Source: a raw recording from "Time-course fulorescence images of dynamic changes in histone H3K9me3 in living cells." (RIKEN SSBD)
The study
The collection concerns Hismet-HP1aCD, a FRET probe for histone H3 lysine 9 trimethylation (H3K9me3), in which full-length histone H3 is linked to the HP1-alpha chromodomain, between CFP and YFP. The available movies are five short photobleaching (FRAP) recordings and two mitosis time-lapses, all in COS-7 cells (African green monkey kidney line).

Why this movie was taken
It is one of the five FRAP recordings, made to compare the mobility of the probe in the nucleus with that of CFP-H3, a K9 reporter and this W41A chromodomain mutant. The mutation is inferred to be meant to disable methyl-lysine binding. Living cells express the mutant; grey is YFP fluorescence, showing where the probe is, not a FRET ratio. Single confocal view, 12.2 x 6.2 µm, of part of one nucleus. 56 frames, 0.2 s apart, 0 to 11.05 s. Frames 1-6 precede the bleach; a spot at the lower right is bleached between frame 6 (1.00 s) and frame 7 (1.25 s), with time and place inferred from time stamps and images. Recorded at 49 x 25 pixels (0.249 µm each) and enlarged 10x, so fine flickering grain is noise. Fixed contrast; no correction for fading. Temperature unknown.

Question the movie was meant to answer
How does YFP fluorescence in the bleached spot behave over the roughly 10 s after bleaching, compared with the rest of the nucleus in view?

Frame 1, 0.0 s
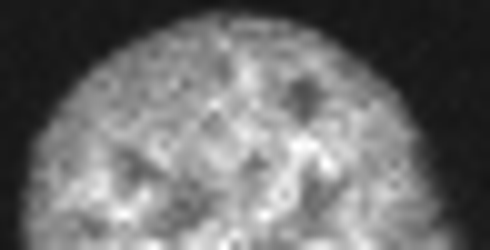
The COS-7 nucleus holds its DNA wrapped around histone octamers, and this cell is packaging an engineered histone alongside its own: full-length H3 fused to the HP1-alpha chromodomain, between CFP and YFP. A working chromodomain cradles methylated lysine 9 in a cage of aromatic residues; W41A presumably breaks that cage, leaving the H3 part as the probe's main hold on chromatin. In other cells, H3 built into nucleosomes exchanges over many minutes to hours, whereas unincorporated nuclear proteins diffuse through a spot this size within about a second or so. Bleaching YFP in a small area will therefore ask which state dominates: a mark that persists means bound probe, while rapid refilling means mobile probe.

Before the bleach, the probe is nuclear and follows a chromatin-like pattern, with little signal in the cytoplasm beyond the curved nuclear edge. It is concentrated in irregular patches and strands, probably denser chromatin, some bordering dim pockets that may be nucleoli or other chromatin-poor compartments. The region near the nuclear edge where the bleach will fall is still filled with moderate, uneven fluorescence. This pattern suggests incorporation into chromatin but cannot prove it, since a single image does not show how long molecules stay; the finest grain is noise.

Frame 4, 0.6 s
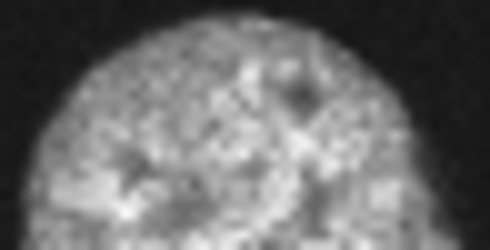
The nucleus is at steady state before the bleach: the dim pocket below the nuclear edge, the strand of concentrated probe beneath it and the dense patch on the opposite side of the nucleus all keep their places through 0.6 s. Only the fine grain flickers, and the small bright block in the region to be bleached is no larger than that flicker. In other mammalian cells, chromatin loci jiggle by roughly a tenth of a micrometre in this time, less than one pixel here, so a stationary pattern is expected.

The stability shows that the chromatin landscape holds still, not that individual probe molecules do. If molecules were leaving and being replaced at equal rates, the same pattern would persist, and only bleaching can separate the two. There is no obvious overall fading over these few frames, so they provide a usable baseline.

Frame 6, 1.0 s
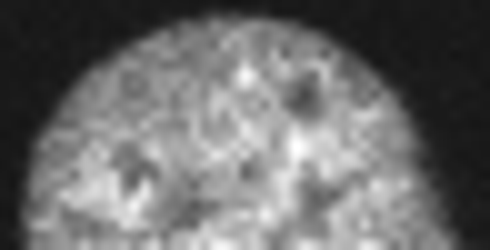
The nucleus has not visibly changed by 1.0 s, the last frame before the bleach. The probe still avoids the pocket below the nuclear edge, and the dense patch beneath it and the one on the opposite side of the nucleus hold their places. Their outlines vary only within the noise. The small block of stronger signal near the bleach site at 0.6 s has dispersed into ordinary grain, which supports reading it as noise rather than a chromatin body.

The chromatin at the site to be bleached carries probe at or slightly above the average level for this nucleus. Between it and the dense strand, however, lies a standing dim pocket that holds only about two-thirds as much probe and is present throughout the baseline. It is probably another chromatin-poor compartment, and any mark made beside it would merge with it and look wider than the area actually bleached. Because the landscape has stayed put for a full second, a new dark area beyond this pocket could be assigned to loss of YFP fluorescence rather than to drifting chromatin. Whether the W41A probe is held or merely passing through remains untested.

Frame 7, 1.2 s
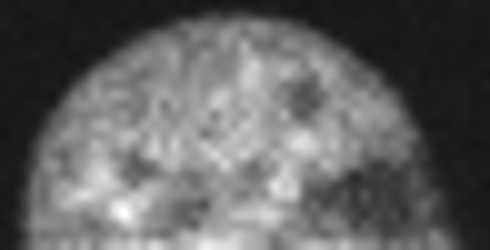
The laser has destroyed YFP in a patch of chromatin about 2.2 µm across beside the nuclear edge, so the W41A molecules there are probably still present but no longer visible. Fluorescence at the centre drops abruptly between 1.0 and 1.2 s to about a quarter of its former level, while the dim pocket below the nuclear edge and the dense patch beneath it keep their places. This points to bleaching rather than chromatin moving away. On its strand side the mark merges with the pocket that was already dim, so it looks wider than it is.

The boundary with unbleached chromatin is already informative. Freely diffusing nuclear proteins in other cells can cross a micrometre or more in a quarter of a second and would have smeared this border, yet it remains fairly abrupt. Much of the probe is therefore probably held on chromatin even with a mutated chromodomain, as expected if H3 anchors it in nucleosomes.

The patch still exceeds the background outside the nucleus. Incomplete bleaching, out-of-focus probe or a small, fast pool that has already entered could each explain this. Chromatin beside it, including the strand, has lost about a tenth of its signal at the same moment, perhaps from the beam's flank or from loss of mobile probe.

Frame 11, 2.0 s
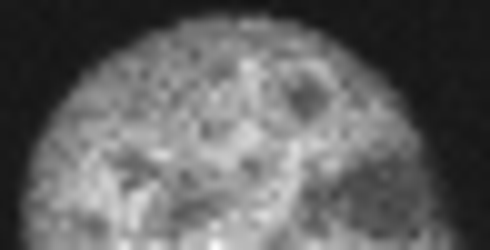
The bleached chromatin regains some fluorescence quickly in the first 0.8 s, then is already slowing. Allowing for fading of the rest of the nucleus, the centre of the patch rises from about 26% of its starting level at 1.2 s to about 38% at 2.0 s, well beyond the frame-to-frame noise, though it is still far below its surroundings. The lift is similar at the centre and on most flanks, with no bright front advancing from the border. That would suit a minor pool of unincorporated probe that diffuses quickly. It would equally suit YFP molecules returning from a reversible dark state without any movement: in other cells, H2B-GFP, which is nearly all bound, shows a false fast component of about 16% that vanishes with a dye that does not photoswitch [PMC4169462]. The gain here, about a sixth of what was lost, is of that size.

Most of the probe is evidently not exchanging on this timescale. The border with unbleached chromatin stays distinct, and the dense strand beside the patch shows no visible draining into it. The dim pocket also holds its place, so chromatin drift does not explain the persistence. This strengthens the idea that H3 holds the probe in nucleosomes without help from a working chromodomain, though slower recovery could still follow.

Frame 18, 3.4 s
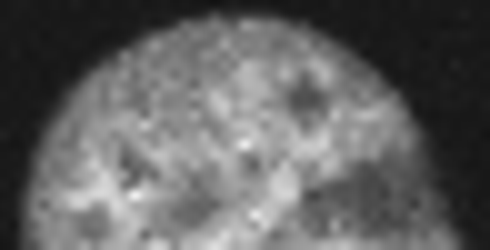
The bleached chromatin has gained almost no further fluorescence between 2.0 and 3.4 s: its centre stays near 36% of the starting level, or 38-39% once fading of the nucleus is allowed for. Most of the W41A probe is therefore still not exchanging about 2 s after the bleach. The patch flickers, and its flank toward the nuclear edge looks slightly lighter now, but neighbouring frames vary by as much. The gain seen by 2.0 s was real and has largely run its course, as expected of a minor fast pool that has equilibrated or of YFP that has returned from its dark state.

The lack of a strong continuing climb also weighs against brief, repeated binding. In mouse cells, HP1 in heterochromatin recovers with a half-time of about 7-11 s [PMC2701926], and such turnover should be lifting the patch steadily by now. Instead the border remains distinct and the dense strand beside it stays bright, as expected if H3 is locked into nucleosomes. This does not show whether the mutation weakens chromodomain binding, because the histone anchor would mask that loss; the companion recordings are needed for comparison.

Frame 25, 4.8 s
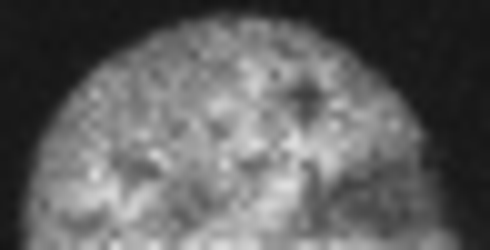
The W41A probe remains largely fixed on chromatin about 3.6 s after the bleach: the patch is still far dimmer than the chromatin around it and has gained only about two to three per cent of its starting level since 3.4 s. The dim notch between the dense strand and the neighbouring chromatin was there before the bleach. Only its outline flickers, so it is not a sign of probe leaving or entering.

The border is informative in a second way. If bleached and unbleached molecules were trading places even locally, the edge would soften and the patch would fill from its rim, yet the mark has neither widened nor become less steep. That puts movement at least a hundredfold below free nuclear diffusion, fitting H3 held in nucleosomes on chromatin that itself barely moves.

The rest of the nucleus has meanwhile faded by about 8%, probably from repeated imaging. This fading nearly cancels the patch's slow gain, so the raw brightness understates whatever small recovery there is.

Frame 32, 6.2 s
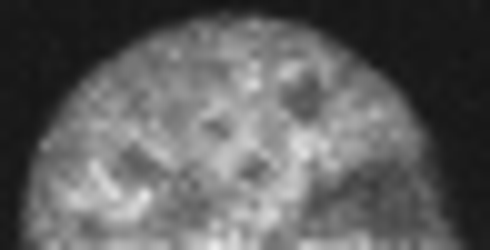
The W41A probe remains held on chromatin 5 s after the bleach, with the patch flickering around the same low level from 4.8 to 6.2 s and its border with the dense strand still distinct. This persistence sets a rough limit. After the first fast gain, and allowing for about 10% fading elsewhere, the patch has recovered only some 6% of what was still missing in about 4 s. If all of that were release at a single rate, bound molecules would stay for about a minute or longer on average. H3 in nucleosomes easily meets that limit, but this recording cannot tell minutes from hours.

The surrounding chromatin keeps its architecture. The pocket below the nuclear edge and the smaller dim pockets near the strand and the dense patch on the opposite side of the nucleus recur in place, although their outlines flicker. They are probably real chromatin-poor compartments, and probe has not visibly redistributed into them, as expected if little of it is free to move.

The nuclear edge alongside and just beyond the bleached patch has crept outward by about 0.14 µm since the bleach, while the opposite edge has moved much less. The nucleus is probably deforming slightly or shifting in the focal plane there.

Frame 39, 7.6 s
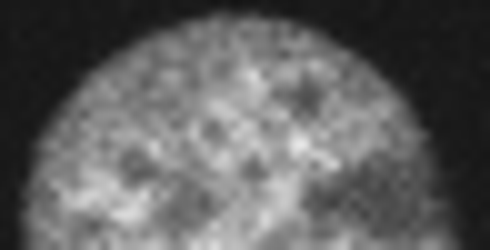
The W41A probe stays put on chromatin through 7.6 s, more than 6 s after the bleach: the raw brightness of the patch shows no sustained gain, only one or two per cent once fading is allowed for, and probe-rich chromatin still borders it on both the dense-strand side and the opposite side. A spot in the dense chromatin beneath the pocket flares at 6.8 s and again at 7.6 s, but it is weaker at 7.4 s, so it is flicker rather than probe gathering there.

The near-plateau says something about how the cell handles this histone. New H3 is known from other work to enter chromatin through chaperones, either at replication forks or at sites of nucleosome turnover, and neither route would renew a whole patch in seconds. Unincorporated fusion, although bulky with its two fluorescent proteins, should still diffuse in within this time. The fast gain in the first second caps that pool at roughly a sixth of the probe, and reversible YFP darkening could account for much of it, so the true pool is probably small.

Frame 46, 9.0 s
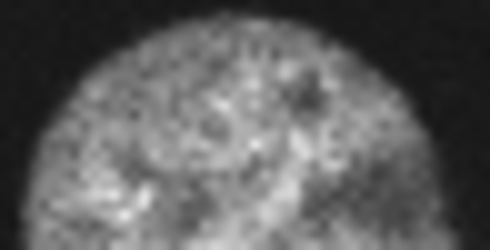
The W41A probe is still held in place on chromatin nearly 8 s after the bleach. The patch stays far dimmer than its neighbours through 9.0 s, and although its flank toward the nuclear edge looks a little softer now, that is within the flicker. The nuclear edge there has kept creeping outward, to nearly 0.2 µm beyond its position before the bleach, and the pocket below it has shifted outward by less than 0.1 µm, so this side of the nucleus is deforming slightly rather than refilling.

The cell does not lack unbleached probe that could refill the patch. The dense strand alongside and the chromatin beyond it have faded by about an eighth but remain much brighter, so what limits recovery is probably release from nucleosomes rather than supply.

The small pocket beside the strand changes outline from frame to frame but keeps returning to nearly the same place. Chromatin in other mammalian cells wanders only a few tenths of a micrometre over such times because the fibre is tethered along its length. Histones carried on it could therefore blur the patch's border slightly, but could not fill a patch 2.2 µm wide.

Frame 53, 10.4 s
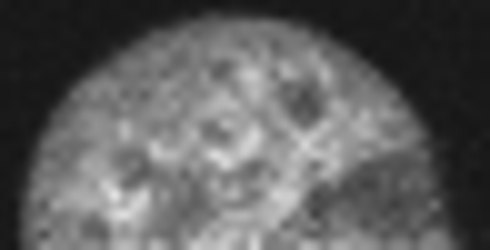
The W41A probe remains fixed on chromatin about 9 s after the bleach. The patch is still far dimmer than the dense strand and the chromatin beside it, with no sustained gain in raw brightness from 9.0 to 10.4 s. Its border toward the pocket is crisp again, so the softer flank noted at 9.0 s was flicker and not the start of refilling.

The answer for this nucleus is therefore a lasting mark with a modest early gain and a very slow creep after it, while the unbleached chromatin keeps its layout but has faded by about 13%. Allowing for that fading, the centre of the patch stands at about 43-44% of its starting level, up from 26% just after the bleach. If all of the creep since 2.0 s were release, the average stay would be roughly 90 s; dark-state return or imperfect fading correction would make the true stay longer. Rapid rebinding nearby could lengthen apparent residence, but H3 wrapped into nucleosomes is the simpler explanation.

A working chromodomain is apparently not needed for this retention, if W41A disables it as inferred. Whether an intact one adds further hold needs the companion recordings, probably over minutes to hours.

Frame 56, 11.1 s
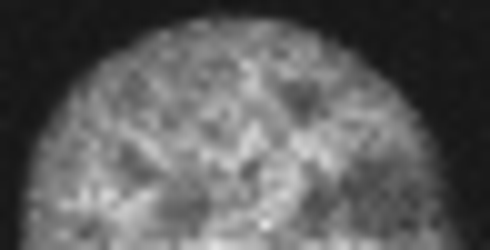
The W41A probe is still held on chromatin at the end of the recording, nearly 10 s after the bleach. The patch remains far dimmer than the dense strand and the chromatin beside it. A paler streak cuts into its strand-side border at 11.1 s, but it is no larger than earlier flicker and cannot be read as probe entering. The pocket below the nuclear edge and the small pocket beside the strand are still in place, so the bleached chromatin has not drifted away.

The H3 part therefore probably sets the probe's mobility on this timescale, which suits a reporter meant to read methylation where it sits. If the bleached molecules remain in their nucleosomes, their CFP should still mark the patch, perhaps more brightly after losing its FRET acceptor; this YFP-only recording cannot test that. Nor can it distinguish very slow exchange from none.

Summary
Chromatin in this COS-7 nucleus carries a probe that joins H3 to a probably disabled chromodomain. If the H3 part is in nucleosomes, it should hold the probe in place; unincorporated molecules would diffuse. From 0 to 1.0 s the probe keeps a stable pattern of dense strands and dim pockets. Between 1.0 and 1.2 s, bleaching darkens a patch about 2.2 µm across beside the nuclear edge, next to a pocket that was already dim. Allowing for fading, the centre of the patch falls to about 26% of its starting level, rises quickly to about 38% by 2.0 s, then creeps to about 44% by 11 s. Its border neither widens nor softens. Most W41A probe therefore remains held for about 10 s, probably through H3.

The rest of the nucleus fades steadily, by 13-14% in all. Meanwhile the nuclear edge beside the bleach creeps outward by about 0.2 µm.

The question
The bleached spot falls abruptly, regains about a sixth of the lost fluorescence within the first second or so and about a quarter by 11.1 s, and remains a clear dark mark. The rest of the nucleus keeps its pattern, stays much brighter and fades slowly. That fading hides the slow creep: the spot's raw brightness is nearly flat from about 5 s.

The movie clearly shows that the spot does not refill within about 10 s. It answers only partly how large the mobile fraction is. In other cells, bound H2B-GFP gave a false fast component of about 16% through reversible darkening [PMC4169462], so the fast gain here is an upper limit on free probe. The companion recording of the intact probe behaves almost identically: about 23% just after the bleach, 42% at the end and about a quarter of the loss recovered. W41A therefore makes no visible difference on this timescale, with one nucleus each.

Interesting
1. Chromatin 1.7-2.7 µm from the bleach centre, including the strand, loses about a tenth of its signal at 1.2 s. It then holds nearly steady while the rest of the nucleus fades, so it regains ground only in relative terms. A small mobile pool evening out, or YFP returning from a dark state, could explain this. Confidence is moderate for the effect and low for the cause. Bleaching fixed cells, or a tag that does not photoswitch, would separate them.

2. The probe is concentrated in strands and patches despite the mutation. H3 density may set this pattern rather than chromodomain recognition of H3K9me3. Confidence is moderate for the pattern and low for the cause. Imaging DNA, CFP-H3 and H3K9me3 staining alongside mutant and intact probes would test it.

3. Several dim pockets keep their places to within about 0.1 µm, while the nuclear edge beside the bleach creeps outward by about 0.2 µm and the opposite edge moves much less. The pockets could be nucleoli or other chromatin-poor compartments; the edge shift could be a slight local deformation or a change of focus, and no such shift is seen at the nuclear edge in the intact-probe recording. Confidence is high that both are real and low for their causes. A nucleolar marker with a DNA stain would identify the pockets, and a nuclear-envelope marker imaged in depth, with and without a bleach, would test the shift.

